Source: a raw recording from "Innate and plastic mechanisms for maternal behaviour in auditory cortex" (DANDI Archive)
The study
The authors image calcium in excitatory or inhibitory neurons of the auditory cortex of female mice while playing pure tones, recorded pup distress calls, and calls morphed to be faster or slower. They ask how much of the cortex's sensitivity to pup calls is innate, and how experience with pups and oxytocin shape it.

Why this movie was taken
It is one of many recordings made to measure sound responses across mice with different pup experience. This is mouse EV35 (C57BL/6), a virgin female co-housed with a mother and litter; left auditory cortex, in vivo. Two-photon imaging of a calcium indicator (type not recorded) in excitatory neurons: a cell brightens as calcium rises with firing. Pure tones in half-octave steps were played, but sound times are not stored, so no change can be tied to a given tone. One grey panel; 232 frames, about 0.26 s apart, 0 to 59.14 s; an excerpt (raw frames 673-906 of 1450). Running mean of 3 frames (0.8 s), which blurs fast changes; light smoothing; fixed contrast, gamma 0.7; enlarged 1.5-fold. No correction for motion or bleaching, so shifts of the tissue or focal plane can mimic brightness changes. Scale not recorded; the view may be rotated or mirrored. The clip was not chosen for its content and may be uneventful.

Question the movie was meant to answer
Which excitatory neurons, if any, change in brightness during a period of tone presentation, when, and how strongly?

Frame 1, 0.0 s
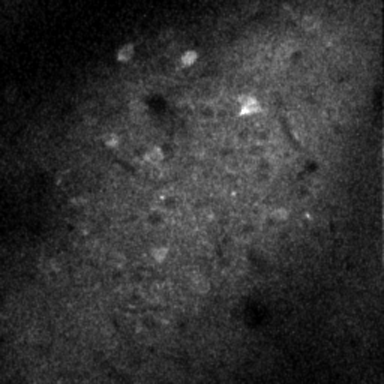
The auditory cortex of this co-housed virgin female is in a sparsely bright state, with a few excitatory cell bodies standing out from a dim mesh of dendrites and axons, the neuropil. Round dark gaps among these processes are probably unlabelled or dim somata and nuclei, while the larger dark patches and thin dark streaks are probably blood vessels, which carry no indicator.

In other work, thalamic and local cortical inputs excite these neurons, inhibitory cells restrict how many fire, and spikes open voltage-gated calcium channels. Calcium then binds the indicator and is cleared over hundreds of milliseconds to seconds, so brightness reports recent firing with a lag. Tones usually recruit small, frequency-tuned subsets of cells, often unreliably. The recording asks which neurons do so here, and how strongly.

One angular neuron is by far the brightest, and two rounder somata nearer the dark margin of the field are moderately bright. A dimmer cell near the largest upper vessel has a faintly darker centre, as expected if its nucleus excludes indicator. A single frame cannot separate recent firing from high resting calcium or heavy indicator expression; filled, steadily bright cells may be overexpressing or unhealthy. Only a rise and decay, without tissue movement, would indicate activity.

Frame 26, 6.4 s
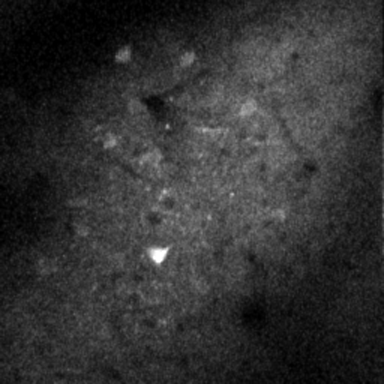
Activity passes from one excitatory neuron to another, without the whole population brightening. The angular neuron that began brightest fades over about 4 s to little above the neuropil, as its calcium is cleared after firing that probably preceded the clip. This makes steady overexpression an unlikely explanation for its initial brightness. One rounder soma by the dark margin brightens by about half over the first 1.3 s and then declines slowly, while the other only dims, so it probably fired briefly as well.

Meanwhile the triangular neuron on the opposite side of the field, dim at first, brightens by 1.5 to 2 s with one thin dendrite faintly lit, falls back by 4.4 s, then rises again to a longer-lasting response by 5.4 s. At that second rise its paired dendrites light up clearly, probably because a burst of spikes spread back into them and opened calcium channels. By 6.4 s the dendrites have faded while the soma stays bright; in cortical pyramidal cells dendritic calcium signals also rise and decay faster than somatic ones [PMC6974354]. Most nearby somata change little, so tissue movement alone cannot explain the two rises. Whether tones drove either burst is unknown.

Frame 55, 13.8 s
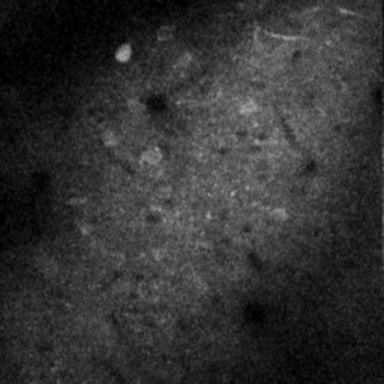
Activity shifts from the triangular neuron to thin processes whose parent somata mostly lie out of view, with two somata also rising. The triangular neuron loses more than half of its excess brightness by 7.7 s, then fades slowly to neuropil level by 13.8 s, completing a second rise and decay that supports a burst of firing. As it fades, a small soma beyond the dim cell, on the side away from the triangular neuron's bursts, brightens from 6.1 s to about 7.2 s and then declines, so it probably fired a short volley of its own.

Scattered puncta light up mid-field by 7.4 to 7.7 s. Some persist to 9.0 s, and a different cluster lights by 10.2 s, when longer, branched processes also brighten near the triangular cell and at the field's edge. These are probably dendrites of neurons above or below the plane, cut across as dots or lengthwise as lines. Back-propagating spikes or local dendritic spikes could both load them with calcium; axons are also possible.

One rounder soma by the dark margin, the one that rose at the start, brightens from 11.8 s to a peak near 13.1 s and is still bright at 13.8 s. Its neighbour does not, favouring firing, although a ring-shaped cell newly visible nearby at 13.8 s could mean a slight focal shift.

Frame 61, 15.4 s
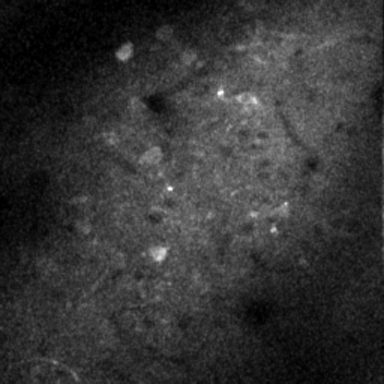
A sparse, nearly synchronous burst of activity recruits the triangular neuron for a third time, with several thin processes. The soma, at the same place and with the same outline as in the first 7 s, is at neuropil level at 14.1 s, brightens by 14.3 s, is brightest near 14.8 s, and is fading by 15.4 s. One dendrite shows faintly at 14.6 to 14.8 s, consistent with a brief volley of spikes followed by calcium clearance. This third response is smaller than the first two. Compact puncta light up with it, one between the soma and the large vessel, others across the field, and one near the site of the angular neuron, with a short tail that shows it is a process.

Most other somata hold steady through the onset, so movement is an unlikely cause. The shared timing suggests common input to several neurons, possibly but not demonstrably a tone, although some puncta could be dendrites of the triangular neuron itself.

At 15.4 s a new bright patch with a dark centre appears beside the tailed punctum, at the outer edge of the angular neuron's site. Other cells and vessel edges change outline about then, and a curved process comes into view, so a focal shift could contribute to this late change.

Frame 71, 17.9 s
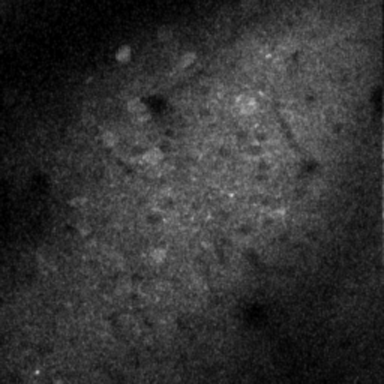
The burst gains one late participant, then dies away, returning the network to sparse, low activity. The patch beside the tailed punctum brightens strongly by 15.9 s and is still bright at 16.1 s, as streak-like processes near it also light up. It forms an arch of two bright lobes around a darker centre, probably cytoplasm and proximal dendrites around a nucleus that excludes most indicator. It lies against the site of the angular neuron that opened the clip, but that cell's bright base stays dark, so this is probably a second neuron partly overlapping it. It fired about 1 s after the triangular neuron, which was already declining. By 16.6 s the arch has fallen steeply, leaving a faint, mottled, rounded shape by 17.9 s.

The triangular neuron keeps fading and is only slightly above neuropil at 17.9 s, and most of the burst's puncta dim by 16.6 to 17.2 s, as expected if pumps and exchangers clear calcium once spiking stops. The rounder soma that fired near 13 s also declines smoothly through this period.

A thin crescent against the large vessel brightens briefly near 17.4 s while the soma beside it hardly changes. It could be weak firing in another neuron or a cell edge moving into focus.

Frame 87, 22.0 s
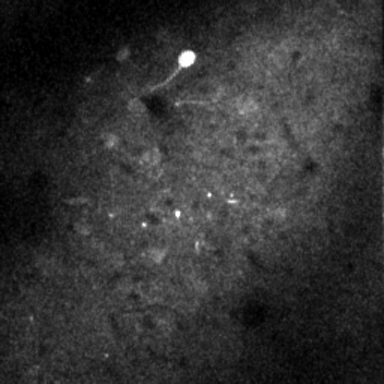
A strong burst of firing now dominates a population that had stayed quiet until about 20 s. The small soma beyond the dim cell, which rose near 7 s, is first: it brightens modestly from 20.0 s, peaks near 20.5 to 20.7 s and is fading by 22.0 s. One of the rounder somata by the dark margin, barely above neuropil at 20.0 s, brightens slightly by 20.7 s and strongly by 21.2 s, when its darker centre shows cytoplasmic calcium surrounding a nucleus that probably excludes most of the indicator. By 22.0 s it saturates the display, so a filled nucleus cannot be inferred. Its process lights up toward the large vessel, probably a dendrite loaded by back-propagating spikes. The other rounder soma only continues its slow decline from its event near 13 s, and a small focal shift could not plausibly produce this whole rise.

A separate thin process beside the vessel brightens by 20.7 s, ahead of this soma's main rise, and is fading by 22.0 s, so it probably belongs to another neuron. Mid-field puncta join at 21.2 s; one fades as others intensify, suggesting staggered activity in several cells' dendrites, perhaps from shared input.

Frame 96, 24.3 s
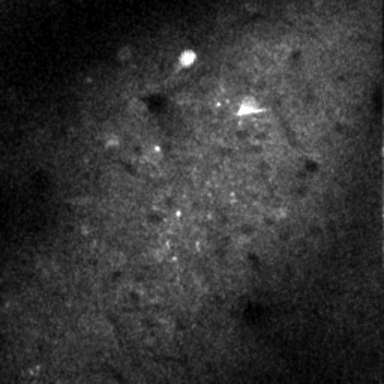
The burst passes to a second excitatory neuron while the first begins to recover. The soma between the large vessel and the far side of the field is only slightly above neuropil at 23.6 s, then intensely bright by 24.1 s. Its place and outline match the angular neuron that opened the clip, now clearly wedge-shaped, so that cell is probably firing again. Signal concentrates along its base and a tapering process, with a dimmer dome above, probably cytoplasm and proximal dendrite beside a nucleus; a crossing dendrite is possible. This is the opposite pattern from the arch-shaped event near 16 s, which lit the far edge and spared the base, and so supports two overlapping neurons here.

A punctum on the dim cell across the field starts by 23.0 s, before this soma, so it probably belongs to another active dendrite.

The first neuron's dendrite fades while its soma stays bright, again consistent with faster calcium clearance in thin processes. The separate process beside the vessel, which had dimmed to baseline by about 22.3 s, is faintly lit again from 23.0 to 23.6 s, then fades, perhaps a second weaker event or a refocusing. Several puncta dim together by 24.1 s, so a focal shift may contribute, but is unlikely to explain the wedge-shaped neuron's large rise.

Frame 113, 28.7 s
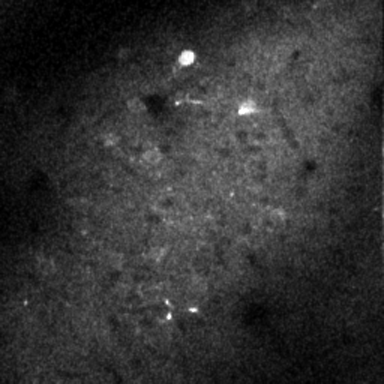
The two strongly active neurons stay loaded with calcium rather than simply recovering. The wedge-shaped neuron's tapering process thins by 25.9 s and its dome dims over the following seconds; its base falls from 27.1 s, then brightens slightly again by 28.4 to 28.7 s, suggesting slow clearance interrupted by a little renewed firing. The mid-field puncta have mostly faded by 25.9 s.

The rounder soma remains at or near display saturation until about 26.6 s, dips below it near 28.2 s and is almost back at 28.7 s. It has therefore probably fired more than once, although a focal shift could cause a dip of this size. From 26.6 to 27.1 s short bright segments appear on both its flanks. At the same time an upright stub beside the large vessel and a faint long process running from it toward the wedge light up. Their shared timing suggests branches of another neuron rather than renewed spiking in the rounder soma, although changed cell outlines mean a focal shift could help expose them. By 28.4 s they give way to the horizontal process beside the vessel that lit near 21 s.

Far from both somata, puncta appear by 27.1 s and brighten strongly by 28.7 s, favouring fresh activity in other neurons' dendrites or axons.

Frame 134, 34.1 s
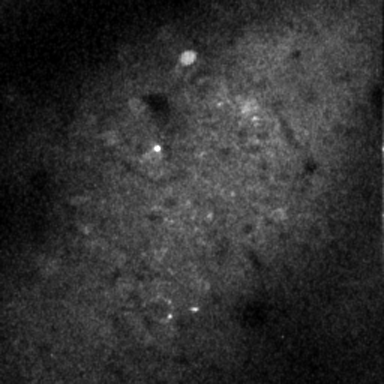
A neuron overlapping the wedge-shaped one fires, then recovers, while the rounder soma finally begins to unload its calcium. The wedge's base brightens a little further to about 29.7 s, then starts to fall just as an arch of two bright lobes around a dark centre rises beside it, appearing at 30.0 s and strongest at 30.5 to 30.7 s. This arch has the shape and place of the one seen near 16 s, and the same tailed punctum lights with it, so it is probably the same second neuron and its dendrite. A focal shift is less likely, because the two parts change in opposite directions and other cells do not follow. Both parts dim by 32.3 s and leave a mottled patch little above neuropil by 34.1 s.

The rounder soma is back at saturation near 29 s, begins to fall about 31.5 s and is clearly below saturation by 33.3 to 34.1 s, so firing has probably slowed or stopped and pumps now outpace entry.

The distant puncta persist until about 32.3 s, then weaken. The punctum on the dim soma that was active near 24 s reappears by 33.3 s and is intense at 34.1 s; the soma itself barely changes, so this is probably another neuron's dendrite.

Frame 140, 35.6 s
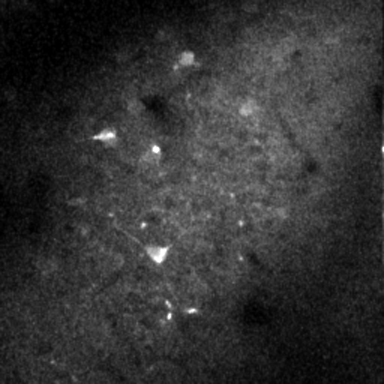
Two excitatory neurons appear to be recruited almost together, probably by shared input. The triangular neuron, at neuropil level at 34.3 s, emerges by 34.8 s and is brightest near 35.3 to 35.6 s. Its paired dendrites light up with it, then begin fading by 35.6 s while the soma stays bright, repeating the back-propagation and fast dendritic clearance inferred earlier. Its place and outline match the cell that burst near 2, 5 and 14.5 s, so this is probably its fourth response.

A small dim soma on the other side of the punctum-bearing cell follows by 35.1 s and is still brightening at 35.6 s. It had risen modestly near 7 and 20.5 s. Now signal is strongest along a tapering streak across its edge, which could be its proximal dendrite or a crossing process from another cell. Frame averaging makes the short lag between them uncertain.

New mid-field puncta appear from 35.1 s and the distant cluster brightens, while puncta around the wedge-shaped neuron fade. Vessel outlines and the still-dimming rounder soma change shape, so a focal shift contributes, but could hardly produce the triangular neuron's coordinated somatic and dendritic rise. The punctum on the dim soma stays intense without that soma brightening, again favouring a separate process.

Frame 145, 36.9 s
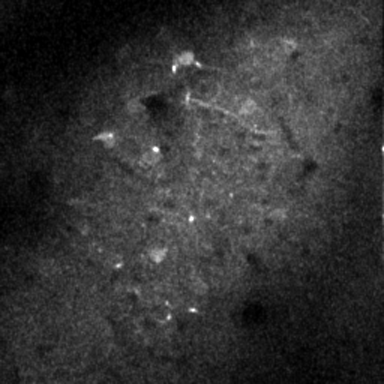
Activity moves from the two recruited somata into processes whose parent cells are mostly out of view. The triangular neuron's dendrites fade almost completely by 35.8 s and its soma declines steadily to a mottled patch by 36.9 s, consistent with calcium clearance after a brief volley. The soma with the tapering streak also dims from about 36 s.

Meanwhile a long process beginning at the upright stub beside the large vessel lights up at 35.8 s and strengthens through 36.9 s. It is probably a dendrite running within the plane. Its far end, beyond the wedge-shaped neuron, rises alongside the near part and peaks slightly earlier, at about 36.4 s, so there is no slow spread outward from the vessel. It passes close to the wedge-shaped neuron, whose soma stays dim, which argues that it belongs to a different cell. Bright spots flanking the rounder soma rise and peak with the stub while that soma does not brighten, so stub, spots and long process are probably branches of one neuron whose soma is out of view. Sharper vessel edges and newly outlined cells suggest a focal shift, which could help reveal them.

A mid-field punctum rises abruptly between 36.4 and 36.9 s, favouring fresh activity.

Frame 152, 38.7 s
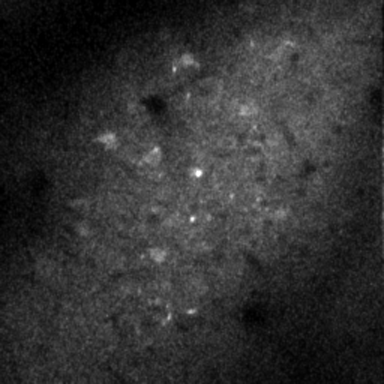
Activity hands over again between processes, while the somata only decline or hold. The long dendrite beside the large vessel empties quickly: its far end fades first and little remains by 37.9 s, as expected when thin branches extrude calcium after spiking stops. The short upright stub at its vessel end outlasts it, fading only by 38.7 s, so the stub may be a separate process or a thicker branch with slower clearance.

As that dendrite fades, a mid-field spot appears at 37.4 s, is intense by 37.9 s and stays bright through 38.7 s. It is probably a dendrite crossing the plane; apical dendrites of deeper pyramidal cells often appear as such dots. A smaller punctum further away peaks near 37.9 to 38.1 s and then weakens.

The punctum on the dim soma fades while that soma persists, further supporting a separate process. Changing vessel and cell outlines suggest a focal shift that could exaggerate the losses, but would hardly explain the new spot's sustained rise.

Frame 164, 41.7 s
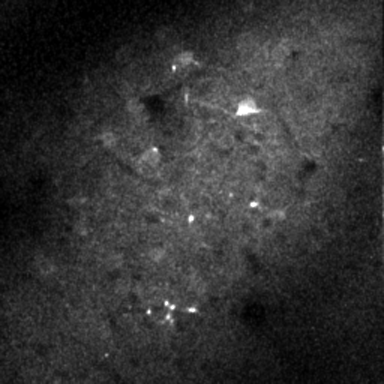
After a lull, a sparse population burst reignites, probably through shared input. The mid-field spot loses most of its brightness between 38.7 and 40.2 s and other puncta dim, as calcium is cleared without renewed firing. By 41.2 s the wedge-shaped neuron, two mid-field puncta and the distant cluster brighten almost together. Their similar timing fits a common volley across several cells, though whether a tone triggered it is unknown.

The wedge-shaped neuron intensifies by 41.7 s, its base brighter than its dome, with the same tapering process as near 24 s. A long thin process also lights up between its base and the upright stub by the large vessel. It follows the course of the process that lit near 36.5 s while the wedge stayed dim, and the spots flanking the rounder soma again rise with it. It is therefore more likely another neuron's dendrite passing by than the wedge's own branch, and the two cells now fire close together.

The punctum on the dim soma brightens from 41.2 s and is intense by 41.7 s without that soma rising, again favouring a separate process. Some somata dim and cell outlines shift, so refocusing may contribute, but could hardly explain such strong, scattered rises.

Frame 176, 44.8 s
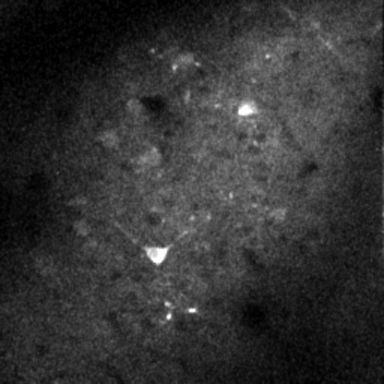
The network hands activity from the wedge-shaped neuron to the triangular neuron with paired dendrites, the cell that fired near 35 s. It sits just above neuropil at 43.8 s, emerges by 44.3 s and is intense at 44.8 s, with both dendrites lit, as expected if a burst of spikes spreads back into them. At 44.3 s the rising soma is dimmer inside than at its edges, probably a nucleus that excludes indicator. Neighbouring somata barely change, so refocusing could hardly explain this rise.

The wedge-shaped neuron's soma stays bright through 44.8 s. The long process passing its base strengthens through 42.2 to 42.8 s, then disappears by 43.8 s, while the upright stub and the spots flanking the rounder soma rise with it and fade more slowly. This repeats the grouping seen near 37 s and again fits branches of one neuron outside the plane, the finest clearing calcium first.

The two mid-field puncta decay by 43.8 s, and part of the distant cluster persists. A new punctum near the dim soma appears at 43.3 s and has faded by 44.8 s, as long processes light up beyond the wedge, suggesting activity in other neurons.

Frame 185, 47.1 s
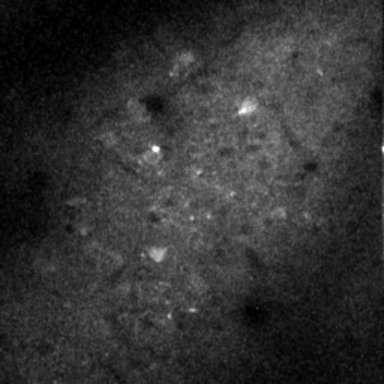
The triangular neuron recovers from its burst as activity reappears in a small process elsewhere. Its paired dendrites are still lit at 45.1 s but nearly gone by 45.6 to 46.1 s, whereas its soma fades gradually and remains above neuropil at 47.1 s. This is the third dendrite-first recovery in a cell of this shape and position, fitting faster clearance in thin branches once spiking stops. The wedge-shaped neuron, distant cluster and long processes beyond the wedge also decline, so the shared volley is probably over.

A mid-field punctum appears by 45.6 s and weakens from 46.3 s. Another, on the edge of the dim soma, emerges at 46.6 s and is intense by 47.1 s. The soma itself barely changes, so this is probably the same crossing dendrite or axon seen there before, active again. Changing vessel outlines indicate a focal shift that may exaggerate some losses, but would hardly produce so strong and local a rise.

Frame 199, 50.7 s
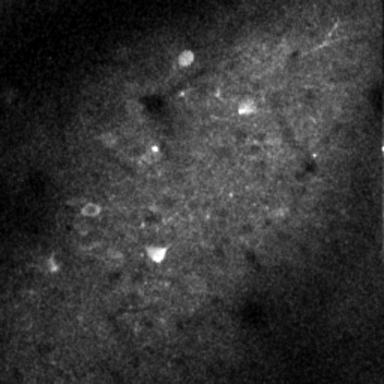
Excitatory neurons fire in sequence here, and then a wider recruitment begins. The wedge-shaped neuron and a rounder soma by the dark margin, probably the one that burst near 21 s, brighten almost together from about 48.6 s. The wedge shows a modest second rise along its base on top of its slow decay. The rounder soma emerges as a ring by 48.9 s and peaks near 49.4 s, with a thin process reaching toward the large vessel as before, probably a dendrite invaded by spikes. It becomes a more uniform disc by 50.7 s, perhaps because calcium reached indicator in its nucleus, though a small focal shift could do the same.

The triangular neuron, still declining at 49.2 s, rises steeply from 49.4 s and is intense by 50.2 s, about 5 s after its last burst. Only a faint dendrite is visible, so this volley may have invaded its branches less, or they lie out of focus.

By 50.7 s a ring-shaped cell, a soma with a short process beyond it, the tailed punctum near the wedge and a distant branched process appear together, suggesting shared input. Refocusing may help, but the triangular neuron keeps its shape. The punctum on the dim soma stays bright throughout, implying repeated activity or slow clearance.

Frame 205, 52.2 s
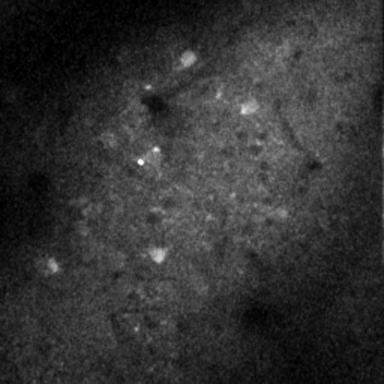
The wider recruitment proves brief: its participants reach their peak near 51 s and then clear their calcium at different rates. The ring-shaped cell is brightest at 50.9 s and has lost most of its signal by 52.2 s, as has the distant branched process. The soma with a short process beyond the ring peaks near 51.2 s and fades more slowly, still clear at 52.2 s, and the triangular neuron dims gradually. Altered vessel outlines point to a focal shift that may hasten some of these losses, though the unequal rates favour real clearance.

The tailed punctum near the wedge-shaped neuron peaks at 51.2 s, and its tail extends to the wedge's outline by 51.5 to 51.7 s before both fade. This is the process that lit with the arch-shaped neuron near 30.5 s, not the upright stub by the vessel, which stays dark. The wedge itself only keeps declining, so the process probably belongs to the overlapping neuron or to another cell, here active without a clear somatic rise.

A second punctum emerges on the opposite edge of the dim soma by 51.2 s and becomes intense by 51.7 s, as the first weakens only later. The soma between them barely changes, so these are probably two separate processes active in turn, not that cell's own firing.

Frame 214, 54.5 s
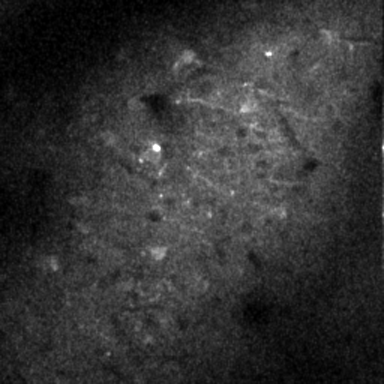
The network passes from a lull into a burst carried mostly by thin processes rather than somata. Through 53.3 s the wedge-shaped and triangular neurons keep clearing calcium. By 53.8 s the vessel-side punctum on the dim soma is intense again while the opposite one fades. This reverses their earlier order without a matching rise in the soma, further support for two separate processes.

By 54.3 s fine processes light up across much of the field, including one from the large vessel to the wedge-shaped neuron and others beyond it, and a distant punctum turns on abruptly. A branched process further out is clear by 54.5 s. The wedge's base brightens only slightly, so its soma may have fired weakly, or these may be dendrites or axons of neurons outside the plane, probably sharing input.

The rounder soma dims as arching branches appear around it, suggesting a focal shift that may expose some processes. Refocusing alone would less easily explain the intense puncta. Any link to a tone is unknown.

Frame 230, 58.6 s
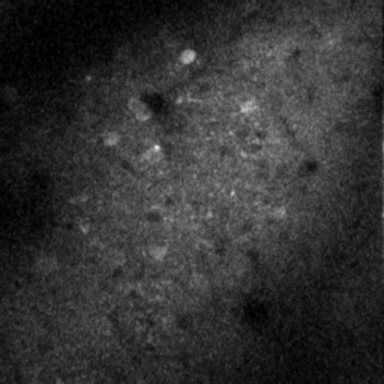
The burst of thin processes ends within about a second, after the wedge-shaped neuron has joined it, and the network returns to sparse activity. The wedge's soma brightens by 55.3 s, is brightest near 55.6 to 55.8 s, and then dims. The beaded process between it and the large vessel peaks earlier, near 55.0 s, and has faded by 55.8 s. It follows the course of the long process seen near 36.5 and 42.5 s, and the upright stub and the spots flanking the rounder soma light with it again, so it probably belongs to another neuron activated together with the wedge. A mid-field punctum brightens by 55.3 s and is lost by 56.6 s. The distant punctum and the one on the dim soma decay more slowly, probably because their calcium load was larger or firing continued.

The rounder soma changes from an arch with lit branches to a bright, compact disc by 57.3 s. It may have fired, but this change of shape makes refocusing about as likely.

By 57.9 s the short horizontal process near the vessel reappears, as near 21 and 28.5 s, without the wedge brightening. At 58.6 s the outer edge of a soma against the vessel starts to brighten, at the site of a faint crescent seen near 17.4 s, and could be starting to fire or moving into focus.

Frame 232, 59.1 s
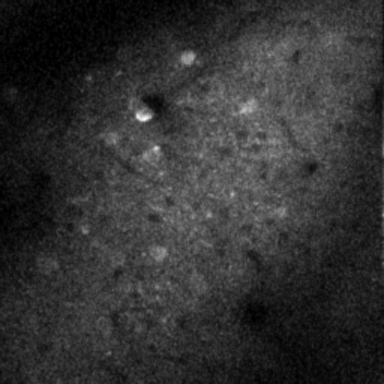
The clip ends as one more excitatory neuron joins, a soma against the large vessel. Its outer edge is faint at 58.6 s, a clear crescent at 58.9 s and an intense one at 59.1 s, probably as spikes load calcium into cytoplasm around a nucleus that excludes most indicator. Faint crescents flickered at the same place near 17.4 and 42.3 s, so the cell was within reach of the plane before and this is by far its strongest rise. The adjoining upper part of the outline changes little, so the elongated body seen at 58.6 s is probably two touching somata, only one of which is firing.

Meanwhile, the short branched process across the vessel is almost lost by 59.1 s and the punctum on the dim soma weakens, consistent with calcium clearance. The rounder and wedge-shaped somata dim slightly and a vessel streak sharpens, so a focal shift probably contributes, but it would hardly explain so strong and local a rise. Without its decay, firing remains likely rather than confirmed, and any tone link is unknown.

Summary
Excitatory neurons in this auditory cortex fired sparsely. Each spike volley probably opened calcium channels, and clearance took about a second in thin dendrites but longer in somata, as in other cortical pyramidal cells [PMC6974354]. Most somata stayed near neuropil level while activity passed among a few cells.

The triangular neuron was the most frequent responder, rising near 1.5, 5, 14.5, 35, 44.5 and 50 s, often with its paired dendrites lit. The angular, later wedge-shaped, neuron was bright at the start and rose again near 24, 41.5, 48.6 and 55 s, with a smaller rise near 29 s. A second, arch-shaped neuron overlaps its outline and fired separately near 15.5 and 30 s. One rounder soma by the dark margin rose at 21 s and saturated the display for most of the next 10 s, with smaller rises near 49 and 57 s, the last possibly refocusing; its neighbour rose near 1 and 13 s and then faded into the background. A small soma near the dim cell rose modestly near 7 and 20.5 s and was crossed by a bright streak at 35 s. A ring-shaped cell and a soma beyond it rose once, near 51 s, and a soma against the large vessel brightened as the clip ended. Scattered puncta, probably crossing dendrites or axons, joined bursts near 14.5, 41, 51 and 54 s. Focal shifts recurred and probably altered some rises and losses.

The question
The movie answers this partly. It shows which visible neurons changed and when: the triangular, wedge-shaped, arch-shaped and two rounder cells most convincingly, because each rose and decayed more than once or strongly while neighbours held steady. The strongest response is the rounder soma's at 22.0 s, but clipping hides its peak. The others can only be ranked roughly, because display brightness is not a calibrated fluorescence change, frames are averaged and focus shifts. Comparing 5.4, 15.9, 22.0, 42.5 and 50.9 s shows different cells active against a mostly unchanged population. In other auditory cortex recordings, repeats of one tone also recruit different sparse ensembles [PMC12685297]. Without sound times or a silent period, however, tone responses here cannot be separated from spontaneous firing.

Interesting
1. The site of the wedge-shaped neuron holds two overlapping cells. At 30 s its base fell while the arch beside it rose, and at 15.9 s the arch lit alone. In the pup-call recording from the same mouse the same two shapes again rose at separate times. I am fairly confident. Averaging the whole patch would give each cell false responses, a known problem with neighbouring sources [PMC8815790]; demixing and a depth stack would separate them.

2. The rounder soma stayed near saturation for about 10 s, with one dip and rebound near 28 s, and was still above half of its clipped peak at 33 s. In the pup-call recording the cell at this position lost half of its signal in about 3 s, so repeated firing is likelier than habitually slow clearance. A focal shift could explain the dip. Targeted electrical recording during imaging would decide.

3. The upright stub by the vessel, the spots flanking the rounder soma and a long process lit together near 27, 37, 42.5 and 55 s, whether or not the wedge fired. They are probably branches of one neuron outside the plane, so scattered signals need not mean many cells. Similarly, two puncta on opposite edges of the dim soma lit in changing order from 50 to 54 s without that soma rising. I am moderately confident; recurring focal shifts could contribute. Sparse labelling and fast volumetric imaging with sound times, silent trials and motion correction could test this.

